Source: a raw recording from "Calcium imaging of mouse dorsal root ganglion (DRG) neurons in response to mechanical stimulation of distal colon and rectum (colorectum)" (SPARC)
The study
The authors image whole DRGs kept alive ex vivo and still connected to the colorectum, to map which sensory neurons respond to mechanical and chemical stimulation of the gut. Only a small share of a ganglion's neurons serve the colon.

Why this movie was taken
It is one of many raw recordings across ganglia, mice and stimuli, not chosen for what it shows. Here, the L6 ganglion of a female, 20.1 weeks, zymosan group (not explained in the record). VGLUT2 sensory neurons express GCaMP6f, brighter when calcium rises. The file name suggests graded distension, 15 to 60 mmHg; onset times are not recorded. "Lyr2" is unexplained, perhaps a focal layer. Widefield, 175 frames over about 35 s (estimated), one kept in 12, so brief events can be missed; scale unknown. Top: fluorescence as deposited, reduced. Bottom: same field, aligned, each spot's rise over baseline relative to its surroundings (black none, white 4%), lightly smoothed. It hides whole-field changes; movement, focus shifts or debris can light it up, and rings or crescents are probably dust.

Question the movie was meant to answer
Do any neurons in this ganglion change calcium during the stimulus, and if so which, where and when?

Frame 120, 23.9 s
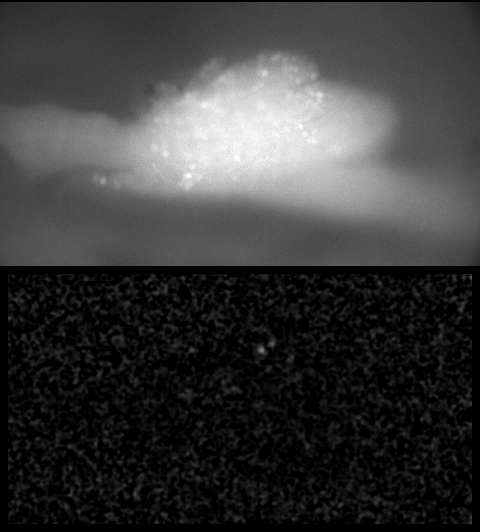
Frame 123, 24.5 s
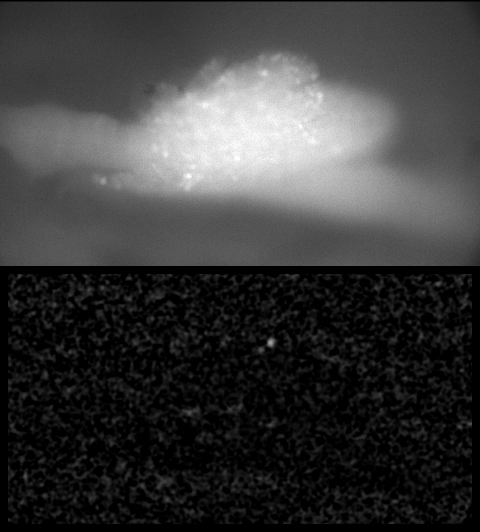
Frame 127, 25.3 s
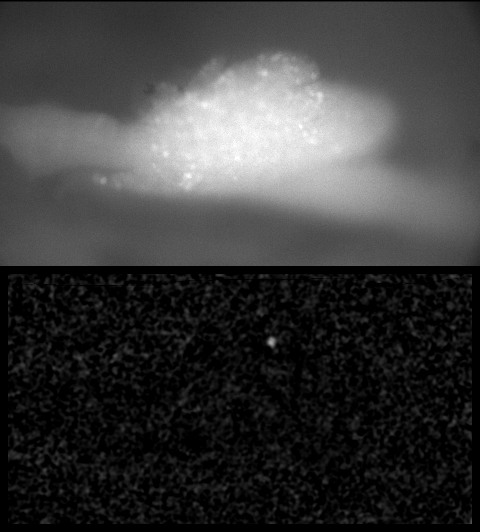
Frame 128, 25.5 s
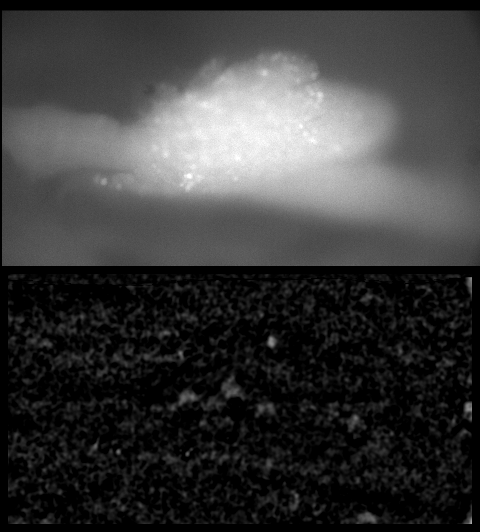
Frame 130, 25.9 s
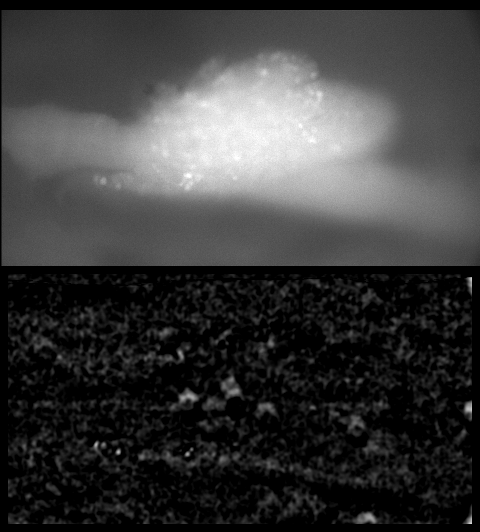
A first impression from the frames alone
A neuron with no clear response in the first three stretches switches on at the third release and stays active to the end, about 11 s. Seen: the outer soma is not visible during the first three holds, appears at about 23.9 s as the ganglion swings back, and reaches 2.3-2.6% by 24.5-25.3 s. It is weaker through the fourth hold and climbs to about 3% by 35.0 s with the ganglion near rest. Known: somatic GCaMP6f in this kind of preparation usually recovers within 1-2 s, so one burst should not last this long. Inference: a stretch of sufficient strength or number may have left this afferent in after-discharge or sensitised. It could also sense wall recoil or luminal flow, or have started firing spontaneously. The zymosan label makes persistent firing worth checking, but the group is unexplained. There is one such onset, so chance timing is possible.

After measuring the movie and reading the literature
Gut-nerve ganglion cell switches on late, stays bright
One cell in a mouse sensory ganglion wired to the gut brightened about when the third of four gut stretches ended and stayed brighter to the end of the film, but other cells there switch on at unrelated times, so the stretch may not be the cause.

First, what is missing: there is no spike recording, no control animal and no stretch-free film at this depth known to precede the distension. One test came out against a release effect. Of four cells with sustained changes in three distension films of this ganglion, only the reported one starts at a release.

That cell is real: a cell body in the upper part of this L6 ganglion was dim through three gut stretches, brightened as the third was released, and was brighter to the end of the film. In the raw panel, realigned by me, its local contrast stays near zero for 23 s, passes three standard deviations at 23.9 s and ends near 2.5-2.7%. The alignment strip places the third release at the same frame. The best control compares moments when the ganglion sat in the same place: hold 1 and the rest after release 3. Between them this cell is the largest rise in the ganglion, 18.8 robust standard deviations. Even and odd frames agree. The film keeps one frame in 12, so brief events may be lost, but thinning cannot create an 11-s rise. During the fourth hold the signal is only 3.1 standard deviations and static contrast also falls, so continuity there is not secure.

The one other film at this depth, a mucosal shear test, shows the cell already bright for five seconds before anything moves, and fading markedly near the end with the tissue in its starting position; that fade is the largest first-to-last drop in the ganglion. Tissue position suggests that this film came next (1.8 px, then 1.4 px). The order is inferred and the gap unknown. Either way the cell is elevated without a current stimulus, which partly meets the first reader's own condition for refutation.

Other cells lit up before any stretch, during the second hold, and about 1.5 s before the fourth release; another was active before shear began. A coincidence is therefore the leading reading, ahead of after-discharge.

Single-spike signals last about 1.3 s and firing above 0.5 Hz sums into a raised baseline. The plateau can therefore be ongoing firing, but a non-spiking calcium rise is not excluded. The parts of the source paper I read or searched do not describe such a cell. The nearest known result is ongoing, intermittent firing in human rectal nerves; what is left as new is one imaged mouse cell body.

Conclusion: the observation is confirmed in one cell; elevation without a stimulus is seen; the release as cause, after-discharge and a zymosan effect are not established.

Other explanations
1. Distension-triggered after-discharge or sensitisation (about 0.25).
For: starts after three rising steps, largest after the fourth, fades in what was probably the next recording.
Against: no on-response in holds 1-3; 3 of 4 sustained changes are not at a release; one mouse, no control.

2. Non-spiking calcium rise, for example a stressed soma (about 0.15).
For: smooth; frame-to-frame noise at the 10th percentile of the ganglion.
Against: it fades in Lyr2_3s. Firing above 0.5 Hz would also sum into a smooth plateau.

3. Wall recoil or luminal outflow (about 0.05).
For: onset at a release.
Against: lasts to the end, absent at releases 1 and 2, no rise to shear.

4. Focus, alignment, averaging or baseline artefact (about 0.05).
For: the tissue moves; a bright cell at about (264,73) loses contrast; motion-locked spots are common in distension films (27 in this one).
Against: O's correlation with the strip is 0.24; position-matched maps; raw counts; even and odd frames agree; it changes in Lyr2_3s with tissue in the same place.

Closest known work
Nearest, PMC5298880 (opened, passages): irregular spontaneous firing in 24 of 28 human rectal nerves, with occasional silent periods up to 30 s. Same: ongoing firing that pauses without a stimulus. Differs: human multiunit nerve recording. What is left as new: one mouse L6 cell body seen switching to a sustained calcium elevation, which is only a new case.
PMC7991386 (opened): same preparation and protocol; single-spike signals last 1.31 ± 0.19 s and baseline climbs with firing above 0.5 Hz. No sustained post-release cell described in what I read.
PMC6513768 (opened in part): GCaMP6f in colorectal somata returns to baseline in 1-2 s; no hits for spontaneous, after-discharge or ongoing.
PMC3791392 (opened, passages): ongoing discharge in mouse colonic afferent endings during maintained stretch, not after it.
PMC4983075 (opened, passages): bladder afferents in cat DRG show firing that depends on prior pressure. Differs: pressure-tracking units.
PMC12140901 (opened, passages): clustered spontaneous DRG firing after nerve injury, none in uninjured ganglia; in vivo, clusters.

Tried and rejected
- Artefact from movement or focus: unlikely after same-position maps and raw counts.
- Bleed from the central responder C at (261,84): rejected; C falls while O rises, and they are separate peaks.
- Rebound dip and recovery across hold 4: not accepted, static contrast also falls.
- O being the L1 cell at (269,65): rejected; about 11 px apart after registration.
- A late L1_2d rise at (272,86), +2.58%, as O: about 10 px away; motion not excluded, not counted.
- Largest O rise against baseline across movies: rejected as a measure, since static contrast differs between files.
- L1 and L3 silence as proof that the state ended: rejected, different focal planes.
- (269,65) in L1_2d as a second release-locked onset: rejected; starts at 28.6 s, before the release.
- (298,88) as a cell that switches on after release 4 (my first draft): withdrawn; already raised in gaps 1 and 2.
- (189,151) in L3_3d, (277,59) in L2_3s: not counted, partly motion-locked (r -0.74, -0.67).

